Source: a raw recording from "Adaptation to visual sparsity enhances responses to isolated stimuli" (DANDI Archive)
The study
The authors use two-photon imaging of genetically targeted neurons in the motion-vision pathways of living, head-fixed Drosophila viewing light and dark patterns. They ask whether and how these neurons adapt to stimulus sparsity, that is, whether contrast changes are rare and isolated or dense.

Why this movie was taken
It is one of many recordings across cell types and flies, not chosen for what it shows, and may be uneventful. Mi1 neurons (ON-pathway medulla cells) in the optic lobe of a female, 2-7 days old, express GCaMP6f (brighter = more calcium; file genotype +;UASGC6f;R19F01; 930 nm excitation). One optical plane. Top: fluorescence. Bottom: difference from each pixel's median in this clip (grey none, white brighter, black dimmer). The clip is one minute, starting about 4.1 min into a 10 min recording: 168 frames, 0 to 59.29 s, about 0.36 s apart, each averaging 3 raw frames, so faster changes are blurred. Times are approximate because the frame rate was inferred. Background subtracted, smoothed, enlarged 2x; contrast fixed within the clip; bleaching not corrected. Speckle is photon noise; paired black and white edges may be tissue motion, faint stripes stray stimulus light. Stimuli and their times are not recorded; scale unknown; the picture may be rotated or mirrored.

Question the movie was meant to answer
How does calcium in Mi1 neurons vary over time and across the imaged field during visual stimulation, and does it depend on stimulus sparsity?

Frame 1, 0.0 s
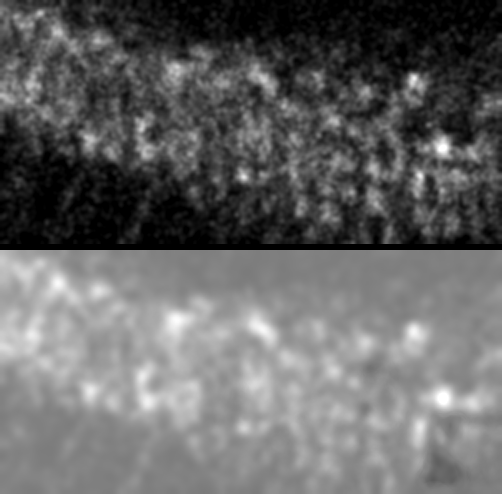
Mi1 neurons repeat once per column across the medulla, so a row of them carries a map of visual space. From other work, light hyperpolarizes the lamina cell L1, whose glutamate inhibits Mi1 through the chloride channel GluClα. Light therefore reduces L1 release, Mi1 depolarizes, and calcium enters its terminals, driving acetylcholine release onto targets that include the ON-motion detector T4. This inversion does not rest on one synapse: losing GluClα throughout the brain abolishes Mi1's ON response, losing it in Mi1 alone does not, and GABA also contributes (PMC6845231). GCaMP6f follows that calcium as a smoothed proxy for voltage. The experiment asks whether this response changes its gain when contrast steps are rare rather than dense.

Mi1 processes fill an oblique band of medulla neuropil, with bright puncta concentrated near both margins on one side of the band. These are probably arbors in separate medulla layers, though the layers cannot be assigned here. Faint strands beyond one margin may be neurites linking layers.

The population starts with calcium above its typical level for this minute: much of the band exceeds its own median, most strongly in discrete puncta, while a small patch lies below it. Broad ON drive shared by many columns would explain this, but uncorrected bleaching also favours a bright first frame. The unevenness probably combines different local drive with uneven arbor density and indicator expression.

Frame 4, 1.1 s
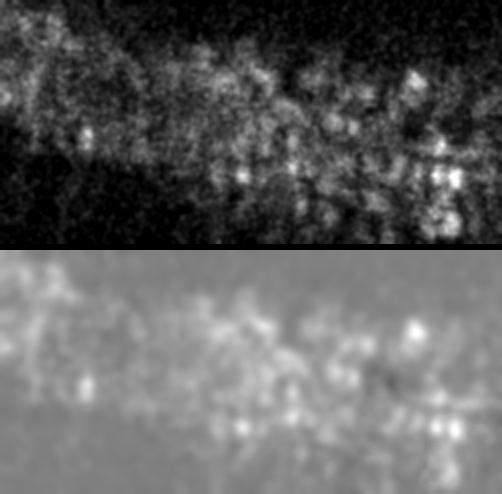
Calcium in Mi1 falls over much of the map while it climbs at one end, so it is not moving as one pool. Arbors through roughly half of the band lose about a third to three-fifths of their excess within the first 0.7 s, but they stay well above their medians, and the middle stretch stays moderately raised. At the opposite end, the patch that began below its median climbs from about 0.4 s, and by 1.1 s it and a nearby pair of puncta are among the brightest sites. A strong punctum just beside them dims meanwhile.

These opposite changes argue against bleaching as the main cause of the bright start, and against one drive shared by all columns. The columns may see different local contrast: renewed L1 glutamate release would hyperpolarize some Mi1 cells while others are disinhibited. The fall is compatible with GCaMP6f's decay over hundreds of milliseconds. Gross sideways motion is unlikely, because a margin punctum near the rising group holds its place. However, the whole neuropil slides by about 1% of the band's depth and its fine texture changes during this second, so a focus shift may account for part of the climb in that group.

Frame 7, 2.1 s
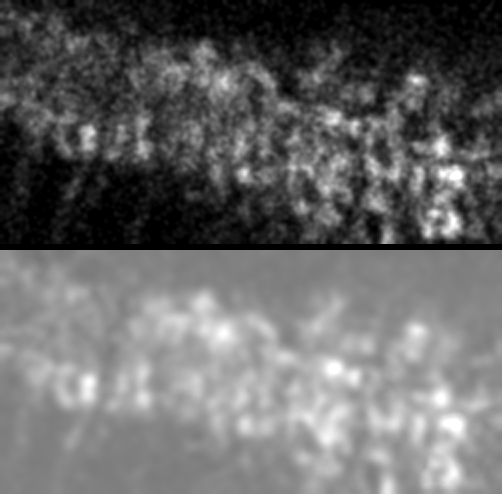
Mi1 calcium now rises across much of the map, in stages and not as one flash. By 1.4 s arbors beside the earlier rising group gain calcium, and the small patch still below its median there recovers. That group stays high. Arbors farther along the band follow: one margin brightens by 1.8 s, then spaced puncta on the opposite margin stand out by 2.1 s, while the far corner, raised until 1.8 s, falls back.

Probably light reached more columns in succession, relieving their Mi1 cells of L1 inhibition, while the corner lost its drive. The spaced puncta could be arbors of neighbouring columns, and similar timing on both margins would fit two layers of the same cells filling together, though column identity cannot be traced. A moving edge or a series of separate contrast steps could give this order. Faint strands beyond the margin also become clearer, from calcium in the neurites or a slight focus shift, which could account for some of the new puncta. Nothing here separates sparse from dense stimulation.

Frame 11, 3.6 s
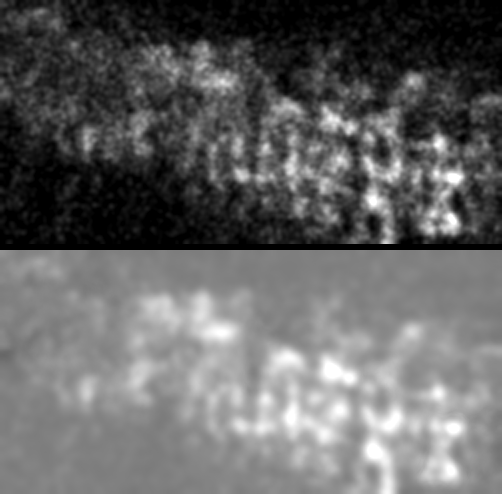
Mi1 calcium withdraws from the far end of the map while the middle stretch and the end that rose first stay near their highest, so the broad rise loses one side. The far end stays raised until about 2.8 s, then falls over the next 0.7 s to near its median. The spaced margin puncta there dim but stay visible, and the faint strands beyond them fade. Loss of ON drive, or decay of the response to an earlier step, would explain this with GCaMP6f smoothing the fall.

In the group that rose first, several puncta remain bright throughout, and by 2.5 s a compact one joins them, continuous with a neurite-like strand, and persists. From other work, the Mi1 response to a light step peaks and then decays to a plateau within 2 s (PMC6845231), so calcium held this long fits either that plateau or repeated ON steps. Arbors in the middle stretch become more sharply patterned by 3.6 s. Slight focus change could contribute to that, to the new punctum and to the fading strands.

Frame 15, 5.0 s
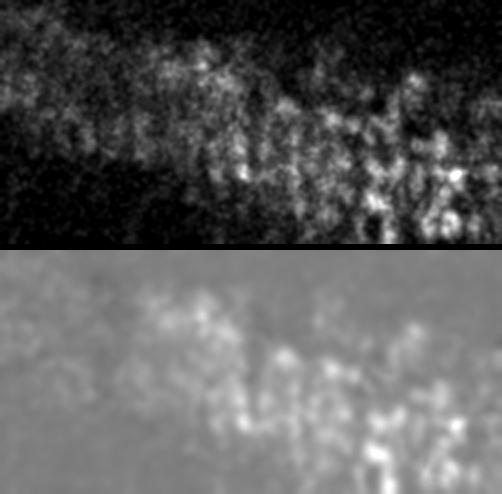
Mi1 calcium now declines even in the columns that had held it, so drive is weakening over most of the imaged map. The far end goes first: its last margin punctum is still clear at 3.9 s and nearly merges into the surrounding neuropil by 4.3 s. The middle stretch and the long-active group stay high until about 4.6 s, apart from one brief dip, then many of their arbors dim together by 5.0 s, though they remain above their medians.

That late, shared step is too abrupt for bleaching. It probably reflects fading responses to an earlier light step, or renewed L1 inhibition across several columns. The decline is uneven: one compact punctum and the arched, neurite-like process keep much of their calcium, suggesting continued local drive or slower calcium clearance. The dip at 4.3 s, recovered by 4.6 s, is shared by the ring-like and arched processes, the long-active group and the middle arbors. The neuropil does not slide measurably then, so a brief common loss of drive is more likely than a focus wobble in one process. Without stimulus times, the decline cannot be called adaptation.

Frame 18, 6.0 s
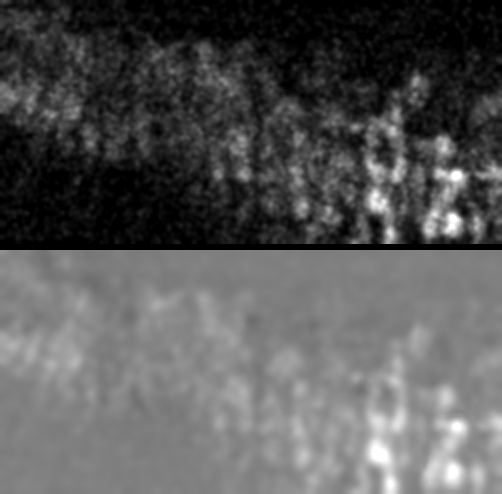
Mi1 calcium is moving apart across the map again: the middle columns keep losing it, the long-active group holds it, and the far end begins to regain it. Puncta along the middle stretch, including those on the margin nearest the strands, fade in steps through 5.7 s and are only slightly above their medians by 6.0 s. In the long-active group, two or three puncta stay strong or strengthen from 5.3 s, so the shared dimming at 5.0 s was only a pause there. A decline common to all columns, such as bleaching or a global loss of gain, therefore fits poorly.

The far-end arbors rise together between 5.7 and 6.0 s, mostly along one margin. Probably light has just released those Mi1 cells from L1 inhibition while the middle columns' response runs down, though one frame cannot show whether this will last. Processes in the active group now outline a dark gap more sharply, which could reflect local calcium loss or a small focus shift.

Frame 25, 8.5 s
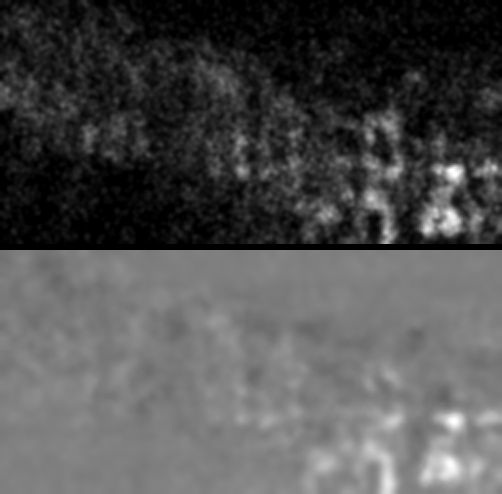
Mi1 calcium falls back over most of the map, leaving a few arbors in the long-active group as the main holders. The far-end rise at 6.0 s proves to be the first of two short pulses: those arbors weaken by 6.4 s, brighten again at 6.7 s and are near their medians by about 7.4 s. Brief releases from L1 inhibition followed by GCaMP6f decay would do this.

The middle columns interrupt their decline. Arbors on both margins brighten between 6.4 and 7.1 s, then fade through 8.5 s. This probably reflects another local light step, with both layers of some Mi1 cells responding together.

The long-active group separates internally. Its compact puncta remain high, while the punctum on the margin away from the strands sinks below its median. Repeated local ON drive or slow calcium clearance could sustain the former. However, from about 6 s the whole neuropil slides by nearly 2% of the band's depth and settles there, at the far end as well as in the middle, and its fine texture changes. A lasting focus offset therefore probably selects particular arbors and exaggerates both the wider fall and the group's prominence. The ring-like processes brighten for one frame at 8.2 s and weaken at 8.5 s, too briefly to separate from focus wobble.

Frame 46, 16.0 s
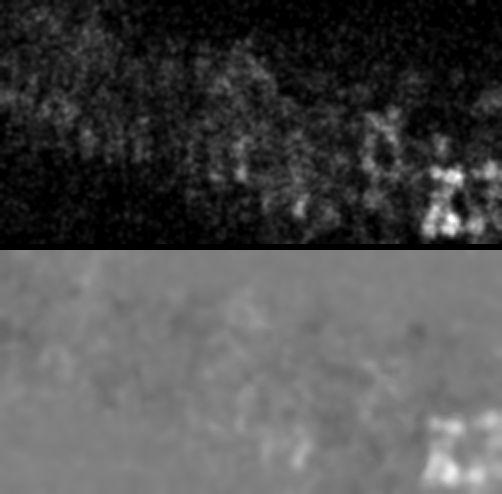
Mi1 calcium now rises and falls in strips that cross the band, each with its own timing, as expected if neighbouring columns follow different points in the visual scene. The ring-like arbor and the arch beyond it recover together at 8.9 s from their dip at 8.5 s and stay high to 11.0 s. Then they part: the ring drops abruptly at 11.4 s, regains some signal at 13.5 s and reaches its median by 14.2 s, while the arch runs down steadily from 11 to about 14.5 s. They are probably arbors of one column in different layers, although their different falls weaken that link. The ring keeps its outline as it dims, which favours calcium loss over a large focus drift.

A middle strip spanning both margins lights up at 11.0 to 12.1 s and is nearly gone by 13.5 s, while puncta between it and the ring peak later and remain weakly raised at 16.0 s.

The neighbouring compact group stays high, apart from losing about half its excess briefly at 11.4 to 11.7 s, just after a small slip of the neuropil, so focus may contribute to that dip. The arch's decline over about 3.5 s outlasts GCaMP6f decay, suggesting that its drive waned gradually or in steps; adaptation is possible but untestable without stimulus times.

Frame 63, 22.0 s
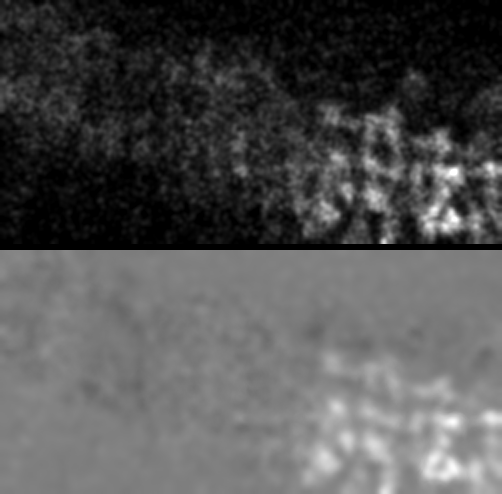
Mi1 calcium changes from a single active group to a block of neighbouring columns. Until 20.2 s the long-active group is the only lasting active site, broken by short events: the group loses about half its excess from 17.4 to 18.5 s and recovers by 18.8 s, the ring-like arbor flashes for one frame at 17.8 s, and a middle strip with the ring brightens faintly at 18.8 s. The last raised middle puncta sink to their medians. The ring and its neighbours flicker again at 20.6 s, and from 20.9 s a few puncta between the ring and the middle begin to rise. The long-active group climbs by about half at 21.7 s, and by 22.0 s the ring, the puncta below it and the arbors on its far side are all bright, through most of the band's depth, while the other half of the map stays near its median.

Probably light has reached a contiguous patch of visual space, releasing those Mi1 cells from L1 inhibition together. However, between 20.6 and 21.7 s the whole neuropil, including its quiet half, slides by nearly 2% of the band's depth, so a focus shift may have sharpened the block and raised the group. The ring's return in the same outline shows that its earlier decline was reversible, but not whether that decline was adaptation.

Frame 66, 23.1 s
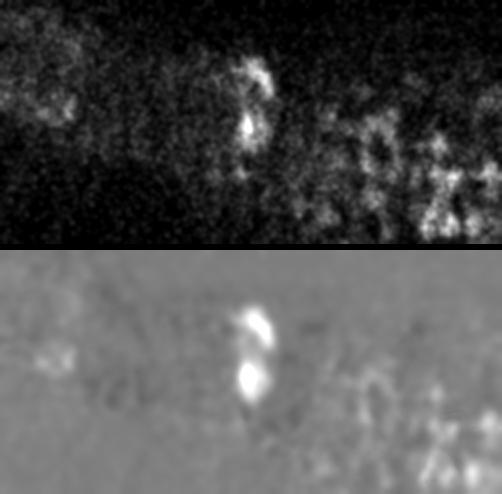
A single narrow strip of the map, probably one Mi1 column, now fills with calcium abruptly, while the block that rose together at 22.0 s runs down. Between 22.7 and 23.1 s a crescent-shaped arbor near one margin and a compact arbor deeper in the band go from near or slightly above their medians to the strongest rise so far. Their shared onset and alignment across the band fit one cell's arbors in two layers, though no connecting neurite is resolved. Neighbouring arbors stay near their medians and the ring keeps its outline, so focus drift cannot by itself explain the flare. A small, strong, local light step could release this cell from L1 inhibition, but spontaneous activity in one cell is possible. Such isolation does not show that the stimulus is sparse.

The ring and adjacent puncta dim after 22.4 s, and the long-active group loses about half its excess between 22.7 and 23.1 s. A waning ON response would do this, but over the same 0.7 s the whole neuropil slides back by about 2% of the band's depth, so part of these losses is probably focus. A few far-end arbors begin a weaker rise by 22.7 s, so separate places are driven independently.

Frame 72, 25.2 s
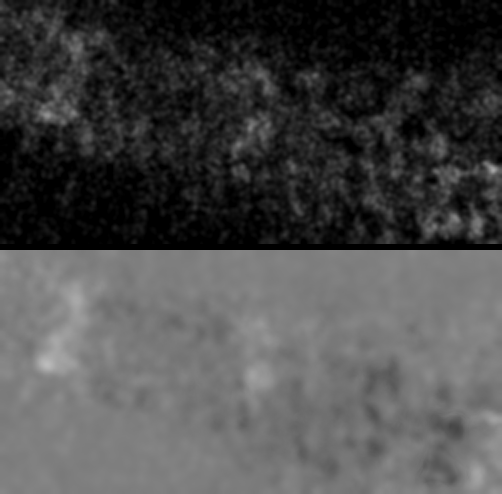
The isolated Mi1 column now clears its calcium, and the long-active group finally lets go. In the column, the crescent and the compact arbor stay strong until 23.4 s, dim in parallel to 24.5 s, pause, then drop close to their medians by 25.2 s. Faint processes bridge the two arbors at 23.4 s, which strengthens the case for one cell with arbors in two layers. A brief depolarization followed by calcium clearance and GCaMP6f decay fits this fall of about 2 s, whether light or spontaneous activity started it.

The long-active group weakens from 23.8 s, and much of it is below its median by 25.2 s, as is the ring. That group's median is itself high, so this means loss of its usual drive, not silence. Its ability to fall argues against a fixed focus offset. The last drop, after 24.9 s, is shared by many columns, so probably L1 inhibition returned broadly, though a focus shift may contribute. Far-end arbors stay raised across the band, so the loss is not global.

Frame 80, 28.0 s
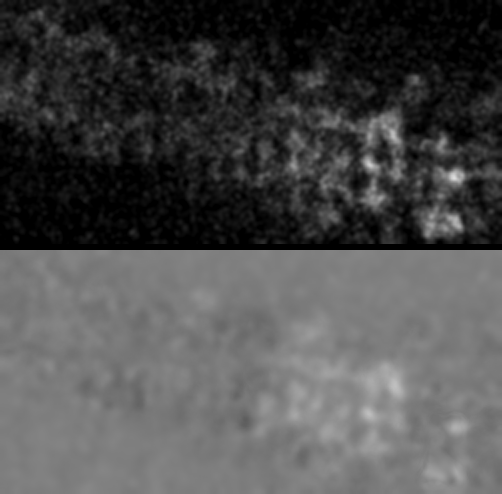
Mi1 calcium drive moves from the far end back to the columns around the ring, ending with a block of neighbours rising together. The far-end arbors fall to their medians by 26.3 s. The ring is back near its median by 25.6 s, so its loss at 25.2 s was brief. The long-active group, however, stays well below its median until 26.6 s, then climbs steadily to its median by 27.7 s. The neuropil holds its position meanwhile, so this slow loss and return are more likely calcium than focus.

Recovery elsewhere is staggered. A small middle arbor brightens at 26.3 s, the ring at 26.6 s, and a punctum beside the long-active group at 27.0 s as the ring dips. The ring then rises again by 27.7 s, and by 28.0 s arbors on its middle side and the long-active puncta join it. Separate local light steps, each relieving L1 inhibition, could produce this order. Ring and nearby puncta hold position, so sideways motion is unlikely, but the single-frame flashes could include focus wobble. The long-active cells' recovery shows that their loss was reversible; it does not reveal a gain change.

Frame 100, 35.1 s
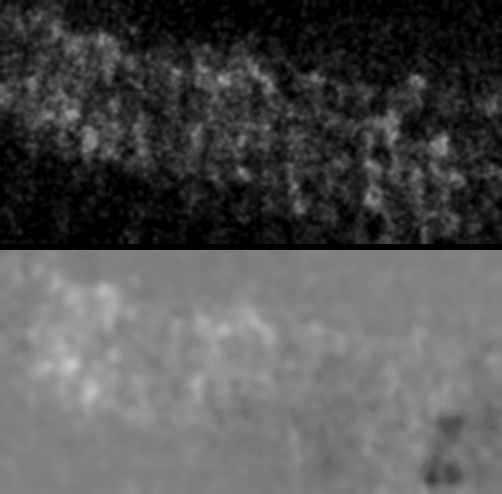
Mi1 calcium changes sides over this interval: the long-active group peaks and then loses its drive, while columns at the far end and in the middle take over. The 28.0 s block first spreads farther toward the middle, peaking at 28.4 s, and that side fades by 29.1 s. The group's two compact sites brighten together to a strong peak at 30.2 to 30.5 s, linked by a faint process, and by 35.1 s both are well below their medians. They are probably arbors of one cell in different layers.

The ring and the punctum at its foot rise together at 30.5, 32.7 and 33.4 s, while the arched process beyond them joins only weakly after 30.5 s, so it may belong to a different cell.

The outermost far-end columns flash at 30.5 s and are back near median by 31.6 s. Columns slightly nearer the middle rise from 34.1 s, joined by middle margin arbors at 35.1 s. Probably light and dark moved to different columns, with L1 inhibition returning to the long-active group. Most of that group's fall comes before 33 s while the neuropil holds its position, as expected from falling calcium. Its last step below the median coincides with a slide of about 1% of the band's depth at 33 to 34.4 s, in both halves of the map, so a focus shift probably adds to it.

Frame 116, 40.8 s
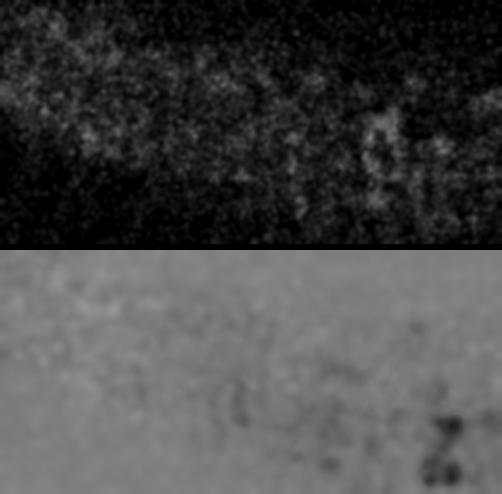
Mi1 calcium drains from most of the map, leaving a quiet period with little net ON drive. The middle columns return close to their medians by 36.2 s, while far-end arbors on both margins hold on until then and mostly fade by 36.9 s. Puncta on one far-end margin regain a little calcium at 37.6 to 38.3 s, lose it by 39.1 s and flicker once more at 40.1 to 40.5 s. The fast first fall fits an ended light step followed by calcium clearance and GCaMP6f decay.

The long-active pair stays far below its median throughout and is slightly deeper by 40.8 s. Its outline is still faintly present in place, so the cells have not left the plane entirely. Its low level outlasts indicator decay, so its usual drive probably remains absent or L1 inhibition persists, though a partial focus shift is possible. The ring dips at 36.9 s, then regains a clear outline by 39.1 s and stays near its median, so it stands out because its neighbours are quiet, not because it responds strongly.

Bleaching may lower this late baseline, but it cannot explain the staggered falls. Fewer active columns do not by themselves indicate a sparse stimulus or adaptation.

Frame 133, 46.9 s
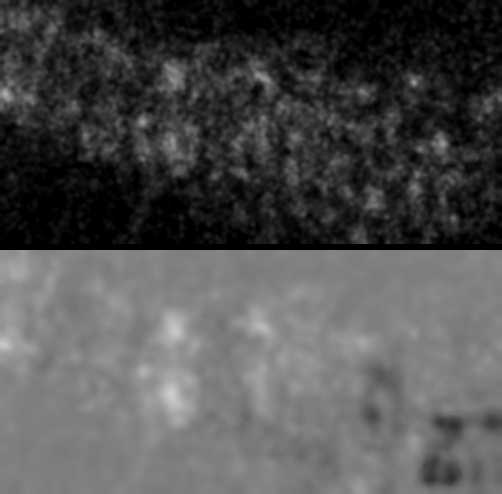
Mi1 signals break the quiet period in separate columns, returning to the far half and middle of the map while the ring loses its own. Until 44.7 s the band stays near its median, apart from weak rises at 44.0 s in a far-end strip and a punctum beside the long-active pair. From 45.4 s, and clearly by 45.8 s, two strips crossing the band brighten, and by 46.9 s the one nearer the far end is strongest, with compact arbors near both margins. Their shared onset suggests the same Mi1 cells filling in two layers, and the quieter gap between strips suggests separate columns. Outermost far-end arbors also brighten at 46.9 s.

Local light steps relieving L1 inhibition could do this. However, the fine texture of the whole band, from the far end to the arbors around the ring, begins to change over these same two seconds, and strands beyond the margin come into view. The imaged plane is therefore probably shifting, and the strips' steady brightening may partly be arbors entering focus. The ring, still outlined at 45.8 s, turns into a dark outline by 46.9 s; that is more likely loss from the plane than local calcium loss. The long-active pair stays low, now for over 11 s, yet strong signals elsewhere argue against bleaching or a map-wide loss of gain.

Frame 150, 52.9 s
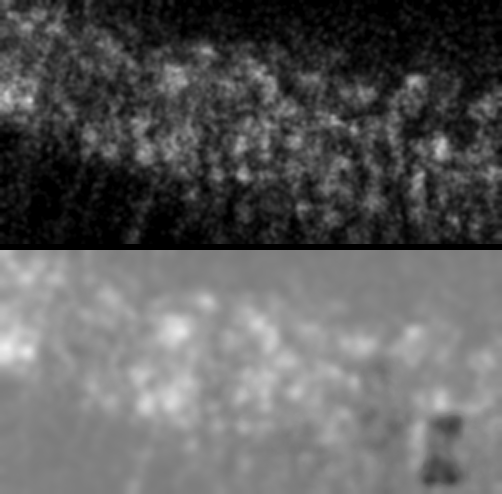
Mi1 calcium shifts from isolated strips to repeated pulses shared by much of the map. The first broad pulse comes at 48.6 s, for a single frame, reaching the far-end arbors, both strips, the middle and a punctum beside the long-active pair. Others follow at 50.1 s, 50.8 to 51.2 s and, broadest and strongest, 52.9 s, with troughs at 49.4 to 49.7 s and 51.8 s. Probably successive light steps covering many columns relieve their L1 inhibition. Bright arbors gain most and faint ones least while the pattern between them is kept, as expected of a shared calcium rise; stray light would add evenly to all tissue.

The long-active pair stays below its median even as arbors beside it brighten, but its site brightens slightly with the 52.9 s pulse. An elongated process next to it and diagonal strands, faint before 46 s, now persist, and the texture change across the band completes by about 48 s and then holds. The tissue therefore probably settled at a different depth, where the pair and the ring lie partly out of focus, and their lasting deficit says little about their drive. The ring's partial recovery at 52.9 s follows the shared pulse. Similar responses recurring show no clear loss of gain, but cannot test adaptation.

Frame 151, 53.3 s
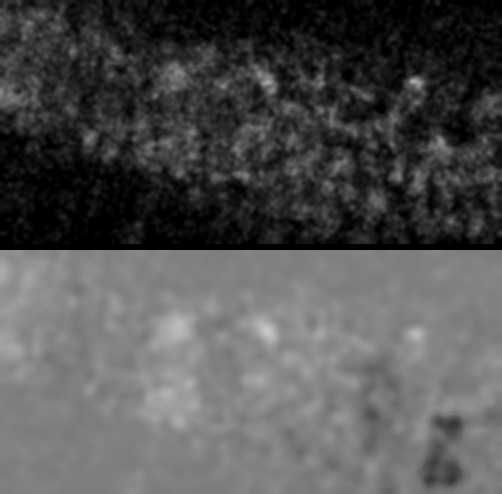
Mi1 calcium falls across most of the map within one 0.36 s frame, ending the broad rise at 52.9 s almost as soon as it peaked. The far-end arbors lose about two-thirds of their excess on both sides of the band, and many middle arbors return close to their medians. The strip nearest the far end loses just under half and keeps a weaker, more diffuse rise near both margins, while one middle margin arbor and a compact punctum toward the long-active pair stay clearly raised.

Renewed L1 inhibition or the end of a brief light response could stop calcium entry in many columns. The fall is fast but plausible for GCaMP6f: in another fly of this study, Mi1 loses about half of its excess per frame after a brief shared response. The elongated process beside the pair dims by about the same third of its brightness as the middle arbors, and the neuropil barely slides, so little focus change is needed. The pair dims slightly with the rest and stays below its median.

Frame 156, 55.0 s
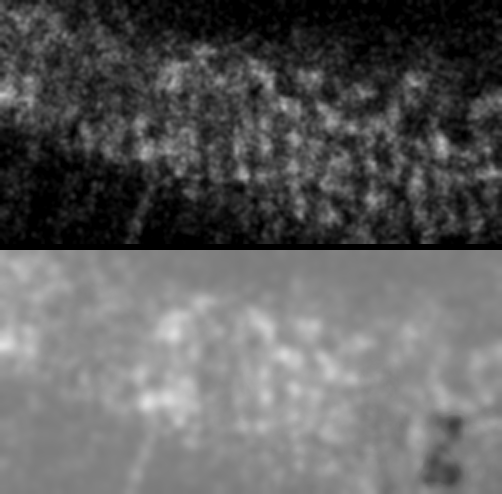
Mi1 calcium rises and falls together across the map while the strip nearest the far end stays raised throughout. That strip exceeds its median near both margins in every frame, as expected if its Mi1 cells keep receiving ON drive, although a plane that now favours its arbors could also keep it bright. Far-end and middle arbors brighten at 54.0 s, weaken by 54.7 s and brighten again at 55.0 s, when many middle puncta stand out.

Light steps relieving L1 inhibition in many columns could produce these pulses. The diagonal neurite beyond the margin brightens at the same two moments, and a dim patch around the ring nearly disappears with them, returning between. Each site gains roughly in proportion to its own brightness and the fine pattern of arbors does not change between peak and trough, so a shared calcium rise explains these better than focus movement does.

The long-active pair stays far below its median but rises slightly at 55.0 s, so it is not excluded from the shared drive; its steady deficit may be lost focus, weaker drive or both.

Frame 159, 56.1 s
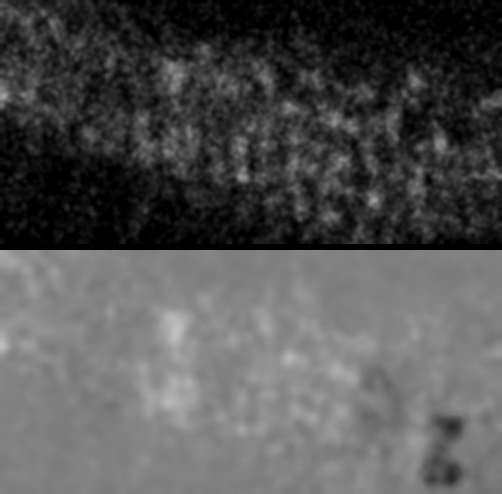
Mi1 calcium runs down across most of the map over about a second, leaving the strip nearest the far end as the clearest site of continued drive. An outer far-end arbor peaks at 55.4 s and then falls quickly, while middle arbors hold until then, weaken at 55.7 s and are mostly only slightly above their medians by 56.1 s. This staggered decline is slow enough for calcium clearance and GCaMP6f decay after ON drive ends or L1 inhibition returns. The strip dims too, but stays raised near both margins.

The ring slips from slightly above to slightly below its median by 55.4 s and stays there to 56.1 s, a change no larger than its recent frame-to-frame variation, so it does not by itself show a local calcium loss. The diagonal neurite fades with the strip it meets and still shows faintly, as expected if it shares that calcium, so the decline needs no focus shift.

The long-active pair rises slightly with the pulse and sinks with the decline, so it follows the shared changes weakly while remaining low.

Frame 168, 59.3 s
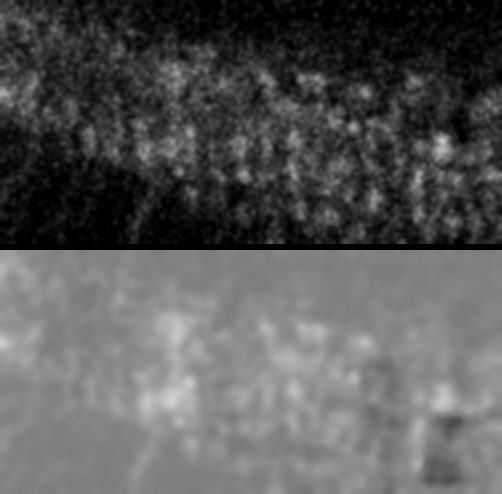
Mi1 calcium runs through two more shared pulses and begins another, still centred on the strip nearest the far end. Many arbors brighten for one frame at 56.4 s. The strip then strengthens again from 56.8 s and peaks near both margins at 57.2 to 57.5 s together with many middle arbors. It eases slightly to 58.2 s and drops within one frame to a trough at 58.6 s. Calcium clearance and GCaMP6f decay after brief ON drive would give this. The whole map is rising again by 58.9 s, and middle margin puncta stand out at 59.3 s.

The diagonal neurite, which meets the band beside the strip, brightens with the pulses at 57.5 and 59.3 s. It may carry the strip cells' own calcium. The ring is near its median from 57.2 to 58.2 s and low at 58.6 s, in step with the shared pulse.

A punctum bordering the long-active pair follows all three rises. The pair itself stays low, and its deficit shrinks at 59.3 s by about as much as in other pulses, so this is probably the shared drive and not a recovery. Mi1 columns remain responsive to the end; without stimulus times, dependence on sparsity stays untested.

